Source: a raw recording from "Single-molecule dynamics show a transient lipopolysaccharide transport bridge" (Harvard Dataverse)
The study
The authors label one subunit at a time (LptA, B, C, D or E) of the machine that carries LPS from the inner to the outer membrane, and film single molecules in bacteria (inferred to be live Escherichia coli). Other sets vary LptC or an LptC-LptA fusion, or inhibit LpxC.

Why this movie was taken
It is one of several untreated LptB recordings, in a collection covering each subunit. LptB is the cytoplasmic ATPase of the inner-membrane complex. Yellow to white: labelled LptB (tag and dye unknown) by TIRF, which lights only the cell side next to the coverslip. Blue: cell bodies from one inverted phase-contrast still taken about 46 s earlier, repeated in every frame; it cannot show change and may be offset. 150 frames, 0.10 s apart, 0 to 15.2 s, the start of a 61 s recording; no stimulus recorded. Spot-rich 30.7 µm crop, 0.080 µm per pixel, smoothed, static background subtracted, fixed contrast, no bleach or drift correction. Brightness and spot counts cannot be compared between movies. Spots may vanish by bleaching, blinking or leaving the lit zone; some may be dye on the glass.

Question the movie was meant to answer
How do individual labelled LptB molecules behave over time in untreated cells?

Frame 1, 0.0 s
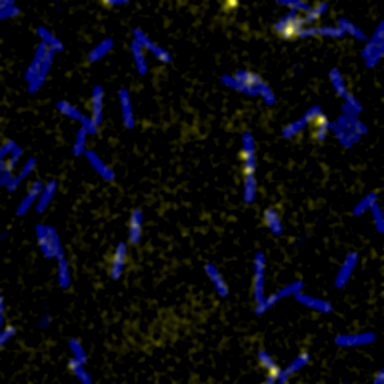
The machine being filmed carries LPS from the inner membrane, where it is finished, to the outer membrane. From other work, two LptB ATPases in the cytoplasm dock beneath LptF and LptG, and ATP binding and hydrolysis drive extraction of LPS from the inner membrane [PMC5548808]. LPS then passes to LptC and along an LptA bridge through the periplasm to LptD/E, which inserts it into the outer leaflet. Only LptB is labelled here, so movement has to report its binding state: LptB in a free inner-membrane complex should wander, LptB in a complex bridged to the nearly immobile outer membrane should stay put, as another inner-membrane protein does when linked across the envelope [PMC5852019], and undocked cytoplasmic LptB would probably blur within one 0.1 s frame.

At the start, the rod-shaped cells show sparse labelled LptB. Most have no distinct spot. The long central cell narrows to a waist near its middle, so it may be dividing or be two cells end to end; it carries two LptB spots close together, both on the upper side of the waist. Others lie in the upper-right cluster and where cells meet near the bottom edge. Of the two neighbouring cells in the close-up, the upper has weak LptB signal centred near mid-cell and the lower has diffuse signal, possibly mobile LptB or background. The brightest spots may hold several molecules; one at the top edge lies over a cell tip cut off by the field. One frame cannot separate bridged from free complexes; persistence and displacement will.

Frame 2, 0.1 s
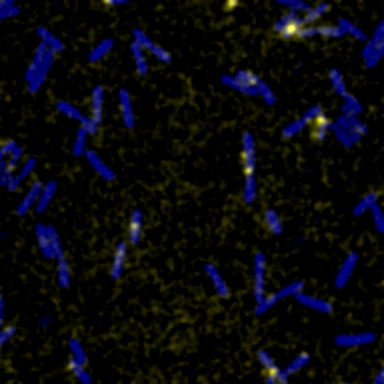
Most bright LptB spots keep their places over this first 0.1 s: those in the upper-right cluster and where cells meet near the bottom edge stay put, as does the lower spot of the long central cell, while its upper neighbour dims. That is not yet proof of bridging. With diffusion typical of inner-membrane proteins in E. coli (roughly 0.1 µm²/s; 0.086 for the transporter TetA over longer distances [PMC3485324]), a free complex would move only about 0.2 µm in one frame, close to the size of the blurred spot. The dimming could be blinking, a step out of the lit zone or noise.

In the two neighbouring cells, the upper one's weak mid-cell LptB brightens in place into a compact spot, and the lower one has signal spread along its long axis, peaking nearer its upper end. Mobile LptB slowing or entering the lit membrane would look like this, but so would single-frame flicker. The spot counts as a docked molecule only if it persists.

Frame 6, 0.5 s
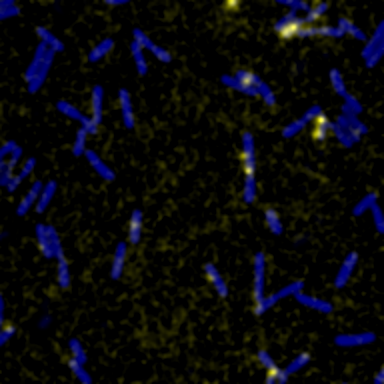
LptB now separates into molecules that stay put and signal that does not. In the upper of the two neighbouring cells, the compact LptB spot passes the persistence test: it remains at mid-cell for 0.4 s, drifting no more than about 0.1 µm, whereas a free inner-membrane complex at the diffusion assumed earlier would typically cover about 0.4 µm. That favours LptB docked in a complex held by its bridge to the outer membrane, though one short track cannot exclude slow diffusion or another anchor. Its fading does not show release.

The lower cell's signal gathers briefly, then weakens to a diffuse haze by 0.3 s, as mobile LptB would, but bleaching or loss of focus would look similar. Faint signal newly seen along a cell to the right is too brief to classify.

In the long central cell, both spots persist, so the upper one's earlier dimming was fluctuation, not departure. The upper-right cluster's brightest spot spreads and regathers, probably several molecules blinking or shifting.

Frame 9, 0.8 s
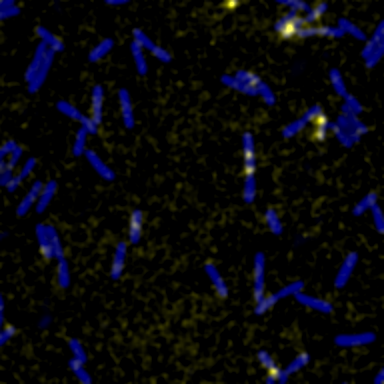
Two LptB molecules in the same cell now behave differently, as expected if the inner membrane holds both free and bridged complexes. In the long central cell, the upper LptB spot holds the cell edge within about 0.1 µm for its first 0.6 s, then moves about 0.3 µm toward the midline by 0.8 s, while its lower neighbour shifts less than about 0.1 µm. The still neighbour rules out sliding of the whole cell or field as the cause. The step matches the roughly 0.3 µm assumed for a free inner-membrane complex over 0.2 s, but a freely diffusing one would typically have covered 0.5 µm during the earlier pause, so this LptB may have been loosely held and then let go. One step cannot show release, nor exclude one molecule fading as another appears, although the spot stays visible throughout.

The mid-cell LptB in the upper of the two neighbouring cells still holds its place, strengthening the case for an anchored complex. In the curved group above the long cell, a compact LptB spot dims and spreads, which could be movement or bleaching.

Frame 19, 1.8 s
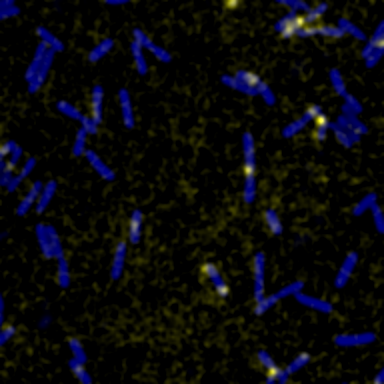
Anchored and unsettled LptB now separate more clearly. In the upper of the two neighbouring cells, LptB stays at mid-cell, wandering no more than about 0.2 µm through another second, although its signal fluctuates. The lower LptB in the long central cell also holds its place. A free complex at the assumed diffusion would typically cover about 0.6 µm in this second, so bridging to the outer membrane is increasingly plausible for both. The central cell's upper LptB signal fades by about 1.1 s, and only faint signal is seen about 0.4 µm nearer the upper pole by 1.6 s; bleaching, a dim state or leaving the lit zone would all fit, so its mobility rests on one short step.

The cell down and to the right behaves differently: LptB is bright at its upper pole at 1.0 s and at its lower pole at 1.4-1.5 s, but both poles are lit together at 1.2-1.3 s and again at 1.8 s. At least two molecules are therefore present, and no pole-to-pole journey is needed, which at over 2 µm in about 0.1 s would be too fast for one membrane complex. Blinking, mobile LptB entering the lit zone or a rocking cell could explain the changing balance.

The curved group's LptB signal returns, so bleaching alone does not explain its earlier dimming unless another molecule arrived.

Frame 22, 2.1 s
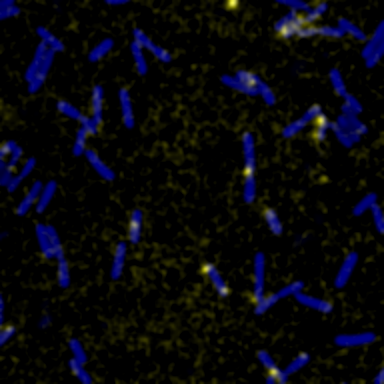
LptB at the two poles of the cell down and to the right now behaves as separate, persisting molecules or small groups. Both polar spots stay visible together throughout these 0.3 s, so the earlier alternation looks more like blinking or brief excursions from the lit zone than pole-to-pole travel, and a rocking cell becomes less likely. The lower spot dims and recovers within about 0.1 µm of its starting place, which favours anchoring. The upper one shifts by roughly 0.2-0.3 µm and returns, so it could be loosely held or free: a free complex would cover only about 0.35 µm in this time, and movement around a curved pole is foreshortened in projection.

The mid-cell LptB in the upper neighbouring cell and the lower spot in the long central cell still hold position, extending the evidence for anchored complexes. New signal at the upper pole of the small cell to the right and beside the V-shaped pair appears only at 2.1 s, too briefly to count as docking.

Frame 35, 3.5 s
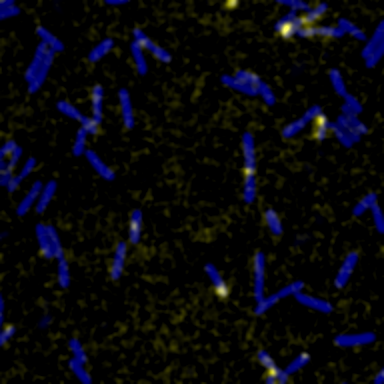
LptB at the two poles of the lower cell now shows different degrees of confinement. The lower-pole LptB remains visible, wandering about 0.2 µm in 1.4 s, as expected for complexes held by a bridge. The upper-pole signal shifts up to about 0.5 µm along the cell, disappears, returns and is gone again at 3.5 s, so my earlier "persisting" was too strong for it. That favours unbridged LptB, or several molecules entering the lit zone in turn. The lower pole brightens as the upper vanishes, so a rocking cell remains possible; a single membrane complex is unlikely to cross over 2 µm in 0.2 s.

In the long central cell, LptB appears in the upper half, shifts roughly 0.5 µm and is lost by 3.5 s, while the mid-cell LptB stays put. This resembles a mobile complex passing a bridged one.

LptB in the upper neighbouring cell spreads briefly, then regathers at mid-cell, still favouring anchoring. Signal in the small cell and beside the V-shaped pair fades, so neither shows stable docking.

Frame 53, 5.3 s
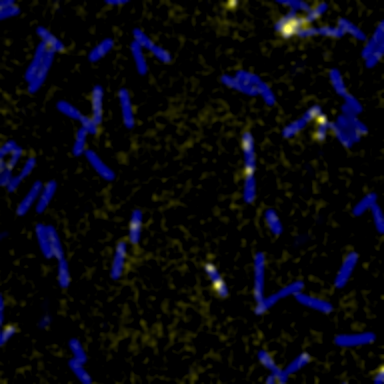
Bridged LptB should hold one address, and the long central cell now gives the best case: its mid-cell LptB, just above the waist, has stayed within about 0.1 µm for 5.3 s, in which a free complex at the assumed diffusion would cover about 1.5 µm. LptB in the upper neighbouring cell likewise remains at mid-cell. Signal comes and goes in the central cell's upper half, probably mobile LptB.

The lower cell changes most, and calling its lower-pole LptB bridged was too confident. That LptB shifts about 0.4 µm near the pole by 4.0 s, dims to 4.6 s, brightens again at 4.8-4.9 s and is gone from the tip by 5.3 s. LptB on the upper flank at 4.5-4.7 s smears along the cell at 4.8 s and is replaced by two sites, one near the upper pole and one nearer mid-cell, so at least three molecules are lit at 4.9-5.0 s. Each new site is about 0.5-0.7 µm from the flank position, as a free complex could reach, but which molecule went where is unclear. The one nearer mid-cell holds still for 0.3 s, too briefly to call docked.

Where cells meet near the bottom edge, long-stationary LptB vanishes between 4.4 and 4.7 s without visible movement, which suggests bleaching or blinking rather than release.

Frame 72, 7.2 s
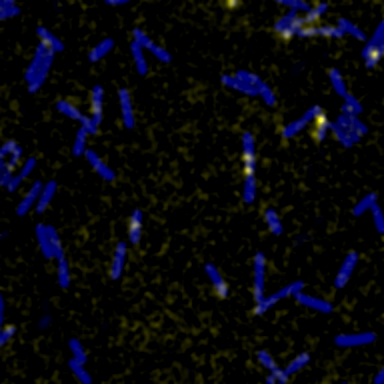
At least three LptB molecules share the upper side of the long central cell's waist. The mid-cell LptB still holds its address. A second lies near the upper pole from 5.3 s, and a third appears about 0.8-1.0 µm from the held one at 6.1 s; all three are lit together several times up to 6.5 s, so the newcomer is not the polar LptB having travelled down and settled. It then drifts only about 0.3 µm by 7.2 s, where a free complex would typically cover about 0.65 µm, so it is restrained at most, and its arrival could be a dye switching on.

The lower cell's two LptB sites vanish together at 5.6 s, but faint LptB is back near the brighter site at 5.7 s. It strengthens by 6.0 s, shifts about 0.6 µm toward the lower end by 6.2 s, stays there to 6.5 s, then weakens. A joint blackout of about one frame fits a brief tilt or coincidental blinking, and the later step suits an unbridged complex.

The bright LptB focus among the crossed cells loses about 40% of its signal between 6.1 and 6.4 s and stays low, as several molecules going dark or leaving the lit zone would. LptB in the upper neighbouring cell remains at mid-cell.

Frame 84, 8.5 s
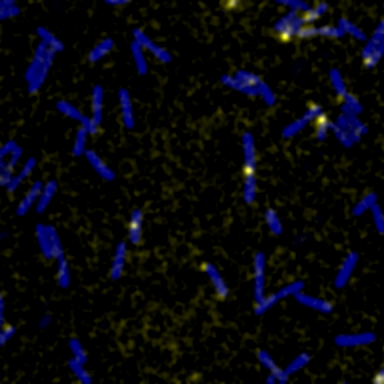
The long central cell shows a bound-looking LptB outlasting its neighbour again. The mid-cell LptB keeps its address through 8.5 s, when it brightens by about 40% without moving, while its neighbour drifts about 0.2 µm farther and is lost at 7.4 s. That neighbour was visible for little more than a second, so it does not qualify as a long-held complex, though bleaching could have ended it.

LptB in the right-edge cell looks mobile. It drops from view, returns by 7.9 s, then shifts roughly 0.5-0.8 µm toward the lower pole between 8.1 and 8.5 s, plausible for an unbridged complex, although exchange with another molecule is possible.

In the lower cell, LptB appears at the upper pole at 8.1-8.2 s with no visible approach along the cell, suggesting unblinking or entry into the lit zone; it then stays within about 0.2 µm to 8.5 s, too briefly to establish docking. LptB in the upper neighbouring cell spreads and regathers around mid-cell, still favouring anchoring.

The focus among the crossed cells partly rebrightens at 8.1 and 8.5 s, so bleaching alone does not explain its earlier drop.

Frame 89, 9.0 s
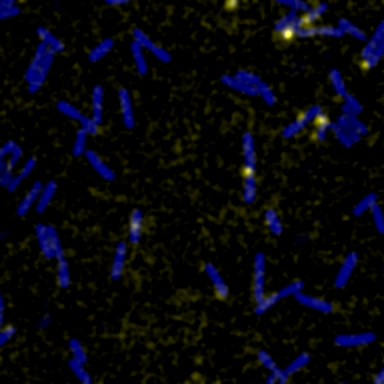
Mobile and held LptB now sit side by side in the upper-right cluster. In the slanted cell, LptB shifts away from the cell's upper end in successive steps, about 1.2 µm from 8.6 to 9.0 s, while the bright LptB beside it stays put. A free complex at the assumed 0.1 µm²/s would typically cover about 0.4 µm in that time, so this LptB is diffusing faster than assumed, or different molecules are appearing in turn; the still neighbour argues against field drift.

In the right-edge cell, LptB that moved earlier stays within about 0.3-0.4 µm of the lower pole. The curved pole could confine it without a bridge.

In the lower cell, upper-pole LptB holds its place until 8.7 s and is gone at 8.8 s, while lower-pole LptB remains but does not brighten. That weakens the seesaw explanation and favours separate blinking, bleaching or escape.

Mid-cell LptB in the long central cell stays at about one and a half times its usual brightness until 8.8 s, then returns to its former level by 8.9 s, all at the same address. A second labelled copy in the same held complex could light up briefly like this, as could one unsteady dye.

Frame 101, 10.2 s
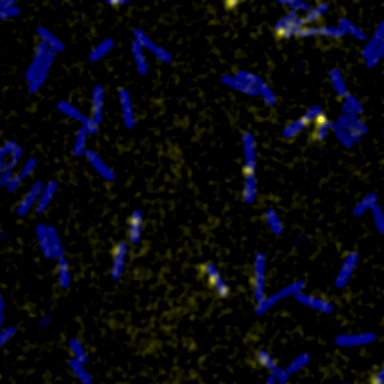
LptB in the upper neighbouring cell leaves the site it had held since the start. It moves toward the flank at 9.6 s and ends about 0.3-0.4 µm closer to the upper pole by 10.1 s, staying visible in every frame. A free complex would typically cover about 0.5 µm in that time, so one complex released, or dragged on a slack tether, could do this, as could a second molecule lighting nearby as the first fades. In the cell beneath, LptB appears on the upper half at 9.4 s, shifts about 0.8 µm to the upper pole by 9.8 s, disappears, then is seen again about 0.7 µm away at 10.2 s, suggesting mobility or exchange.

LptB in the lower cell looks like several molecules with different freedom. The lower-pole LptB settles by 9.3 s and then stays within about 0.2 µm, consistent with bridging, though a curved pole could also confine it. The upper-pole signal drops out at 9.4 and 9.8 s and returns each time with no visible transit. At 10.2 s both poles and the mid-cell flank carry LptB, so at least three molecules are present; seeing all three together further weakens the rocking explanation.

On the mid-cell flank of the V-shaped pair's upright cell, LptB appears at 9.9 s. Mid-cell LptB in the long central cell still holds its address.

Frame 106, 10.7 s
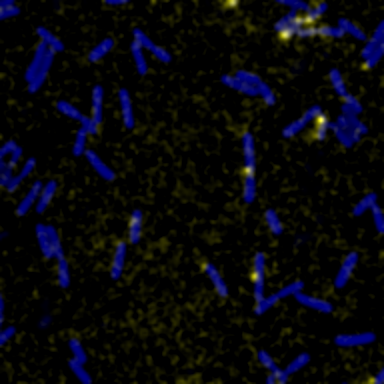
LptB in the V-shaped pair's upright cell now passes a first persistence test. Already on the mid-cell flank since about 9.9 s, it dims at 10.2 s, brightens from 10.3 s and stays visible to 10.7 s while drifting about 0.3 µm toward the upper end. Free LptB would cover about 0.4 µm in those last 0.4 s, but typically more over the whole 0.8 s, so some restraint is likely while binding is not established. Unblinking or entry into the lit zone could explain its arrival without a visible approach.

The lower cell goes from three LptB sites to essentially one. The lower-pole LptB, settled for nearly a second, dims at 10.3 s and is lost by 10.4 s without visible travel, favouring bleaching or blinking over release. The mid-flank LptB shifts about 0.6 µm toward the upper pole by 10.4 s, as an unbridged complex could, while the upper-pole LptB holds on but weakens.

Mid-cell LptB in the long central cell keeps its address, and LptB in the upper neighbouring cell stays near its new position, supporting restraint. The slanted cell's mobile LptB disappears by 10.4 s.

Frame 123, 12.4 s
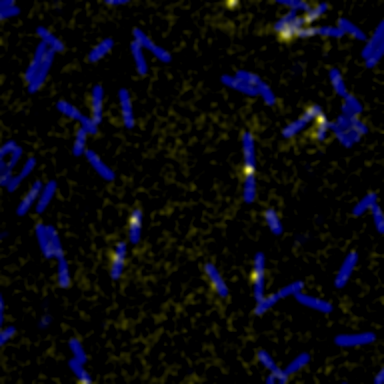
LptB in the upper of the two neighbouring cells now looks held at its new site: it dims at 11.0 s, returns by 11.2 s about a third brighter than at its first site, and stays within about 0.1 µm until 12.4 s, whereas a free complex at the assumed diffusion would cover about 0.7 µm. A complex may have been released at mid-cell and bridged again nearer the pole, but exchange with another molecule would look similar, and the extra brightness could be a second copy or a position closer to the glass.

In the lower cell, upper-pole LptB shifts about 0.6 µm down the flank by 11.0 s, as a free complex could, and is gone by 11.3 s; the faint flank signal at 12.4 s cannot be linked to it.

LptB in the V-shaped pair's upright cell moves about 0.5 µm to the midline by about 11.5 s and remains there, dimmer, until 12.1 s. At 12.2 s brighter LptB lies back at the flank near its 10.7 s site. One locally confined molecule hopping back, or two molecules lit in turn, would explain this.

Mid-cell LptB in the long central cell brightens by about half within one frame at 11.7 s, without moving and with no visible LptB arriving, possibly a second copy recovering from a dark state.

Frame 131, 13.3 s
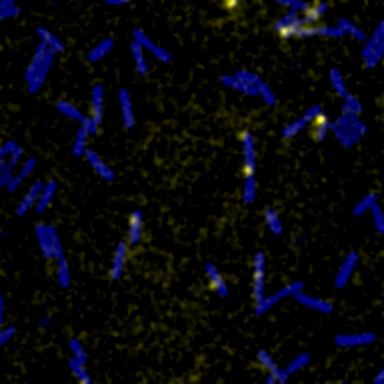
In the lower of the two neighbouring cells, LptB behaves like an unbridged inner-membrane complex. It sits on the flank at mid-cell until 12.6 s, crosses to the midline by 12.8 s and lies about 0.6 µm from its start, toward the lower pole, at 12.9 s, then fades. A free complex would typically cover about 0.35 µm in those 0.3 s, and LptB in the cell above stays within about 0.2 µm, now for 2 s at its new site.

In the long central cell, mid-cell LptB dims between 12.5 and 12.8 s without moving. That fits a second copy going dark; both could belong to one complex, since each holds two LptB. The upper-pole LptB seen at 12.8 and 13.3 s is too far away, nearly 3 µm, to be that copy released.

In the cell down and to the right, flank LptB persists within about 0.2 µm for 0.9 s, favouring restraint. In the V-shaped pair's upright cell, LptB shifts about 0.3 µm to the midline again and holds there within about 0.1 µm from 12.8 s, weakening at the end, which supports local confinement.

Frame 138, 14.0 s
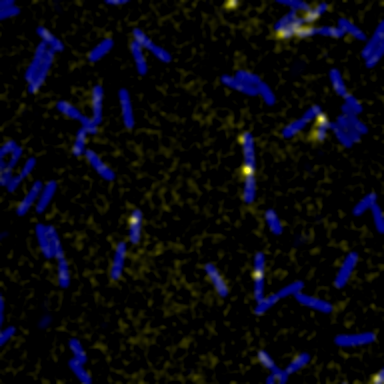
LptB at mid-cell in the long central cell recovers its brightness without moving: it is dim until 13.4 s, bright from 13.5 s, and flickers but stays within about 0.1 µm to 14.0 s. The dark state suggested earlier is therefore reversible, compatible with two labelled LptB in one held complex, though one unsteady dye or small changes in depth could do the same. The upper-pole LptB wanders about 0.3-0.4 µm in 0.7 s, where a free complex would cover about 0.5 µm, so it may be restrained by a bridge or just by the pole.

In the V-shaped pair's upright cell, LptB regathers by 13.4 s and holds within about 0.1 µm for 0.6 s, at the midline site it has kept since 12.8 s. LptB in the upper neighbouring cell also stays put, now nearly 3 s at its brighter site.

In the cell down and to the right, flank LptB fades in place and is gone by 13.7 s. With no visible travel, bleaching or blinking is likelier than release. LptB is visible again at the bottom-right corner, where signal has come and gone before, too briefly to classify.

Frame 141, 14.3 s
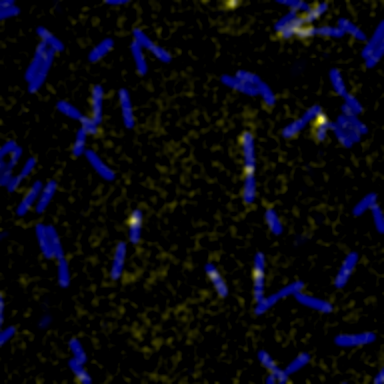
The long central cell's mid-cell LptB drops to a dimmer level again while still at the same site. It stays bright through 14.2 s, then dims within one frame at 14.3 s, its centre shifting less than about 0.1 µm. A sudden drop that leaves a spot behind, back at the level it has shown for most of the time, suits one of two labelled copies going dark in a held complex, though a single unsteady dye could also do this. One dim frame cannot distinguish bleaching from another reversible dark state. The upper-pole LptB holds its site.

In the cell down and to the right, LptB condenses on the upper flank at 14.2 s from diffuse signal along the cell and remains within about 0.1 µm at 14.3 s. Mobile LptB slowing, or a dye switching on, could explain this; two sightings do not establish docking.

The bottom-right corner LptB is gone by 14.2 s, so this latest appearance lasted under half a second and does not show stable binding. LptB in the upper neighbouring cell and the V-shaped pair's upright cell stays put, extending the evidence for restraint.

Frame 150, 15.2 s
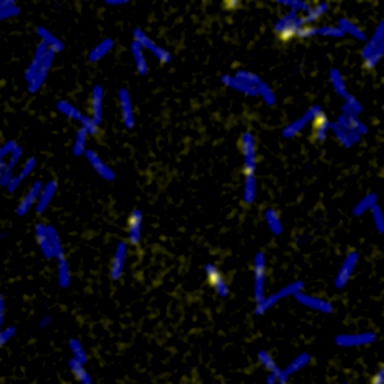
LptB at mid-cell in the long central cell outlives its second brightness level. After the drop at 14.3 s it flickers around the dimmer level it has shown for most of the time, without regaining the bright one by 15.2 s, and all within about 0.1 µm. A held complex, probably bridged, in which one of two labelled copies has gone dark would look like this, but so would one unsteady dye, and less than a second cannot tell bleaching from another reversible dark state. The upper-pole LptB spreads along the flank at 14.6 s, regathers near the tip, then fades at 15.2 s, suggesting loose confinement.

In the cell down and to the right, upper-flank LptB becomes diffuse at 14.9 s and returns within about 0.3 µm of its earlier site, brightest at 15.2 s. That favours restraint with blinking, or a second copy joining, more than escape.

LptB appears in the right-edge cell at 14.7 s and shifts roughly 0.5 µm to the lower pole by 15.1 s, as an unbridged complex could. LptB in the V-shaped pair's upright cell weakens, while that in the upper neighbouring cell holds its site. This window therefore ends with held and mobile LptB coexisting, without a demonstrated switch between them.

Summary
LptB is the cytoplasmic ATPase of a machine that, from other work, extracts LPS from the inner membrane and passes it over a protein bridge to the outer membrane. LptB in a bridged complex should stay put, and LptB in a free complex should wander.

Both behaviours appear. In the long central cell, LptB holds one mid-cell site within about 0.1 µm from 0 to 15.2 s, alternating between two brightness levels in place. In the upper of the two neighbouring cells, LptB stays near mid-cell until about 9.4 s, shifts in view of every frame, then holds a site 0.3-0.4 µm nearer the pole from about 10.1 s. Other LptB moves: about 0.6 µm in the lower neighbouring cell (12.5-12.9 s) and up to 1.2 µm in the slanted cell (8.6-9.0 s). In the cell down and to the right, LptB comes and goes at both poles and the flank, with at least three molecules present at 4.9-5.0 and 10.2 s. No cell visibly changed its overall LptB behaviour.

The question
Partly. Individual LptB spots behave in at least two ways: some stay confined for seconds (long central cell, 0, 1.8, 8.5, 12.4 and 15.2 s), and others shift by 0.3-1.2 µm within half a second (0.6-0.8, 8.6-9.0 and 12.5-12.9 s). Over 0.4 s the most confined quarter of LptB tracks move 0.1 µm or less, close to labelled outer-membrane LptE in a companion recording (typically 0.07 µm), while the most mobile quarter move more than about 0.3 µm. That supports coexisting held and mobile LptB, probably bridged and free complexes. Bridging itself is not shown: many membrane proteins of Bacillus subtilis, which has no outer membrane, also have a nearly static fraction [PMC6120080], and TonB is confined to a region about 0.27 µm in radius in the E. coli inner membrane [PMC5147803]. Glass-bound dye explains few spots here, because nearly all bright ones lie on or within about 0.3 µm of a cell, but another LptB recording does contain a long-lived spot nearly 2 µm from any cell. Lifetimes cannot be measured, because bleaching, blinking and leaving the lit zone also end tracks. Moving tracks are short, and some may join different molecules.

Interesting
1. The longest-held LptB lies about 0.3 µm from a waist in the long central cell, and distinct LptB appears repeatedly above that waist but in no frame below it. The cell may be dividing, with the halves no longer sharing inner membrane, or be two cells end to end; too few labelled molecules below would look the same. From other work, new LPS enters along the cell cylinder and at the division site but not at old poles [PMC11898776]. Confidence is low: this is one cell, and the cell outline was recorded 46 s earlier. Map held LptB in many cells with a division marker such as FtsZ and a membrane dye.

2. LptB in the upper neighbouring cell changes its held site around 9.4-10.1 s and is about a third brighter from 11.2 s. A complex could have been released and bridged again nearby, or another molecule may have replaced or joined it. Confidence is low to moderate. Faster, sparser imaging with a more stable dye would test continuity, and LptC or LptA bridging mutants should lose the held states.

3. The long cell's mid-cell LptB switches between two levels in place, bright at 8.5-8.8, 11.7-12.5 and 13.5-14.2 s, and dimmer otherwise. The switching is clear, but its cause is not: two labelled copies in one complex, or one unsteady dye. Compare brightness steps with a known monomer on the same dye, and use two-colour LptB labelling.

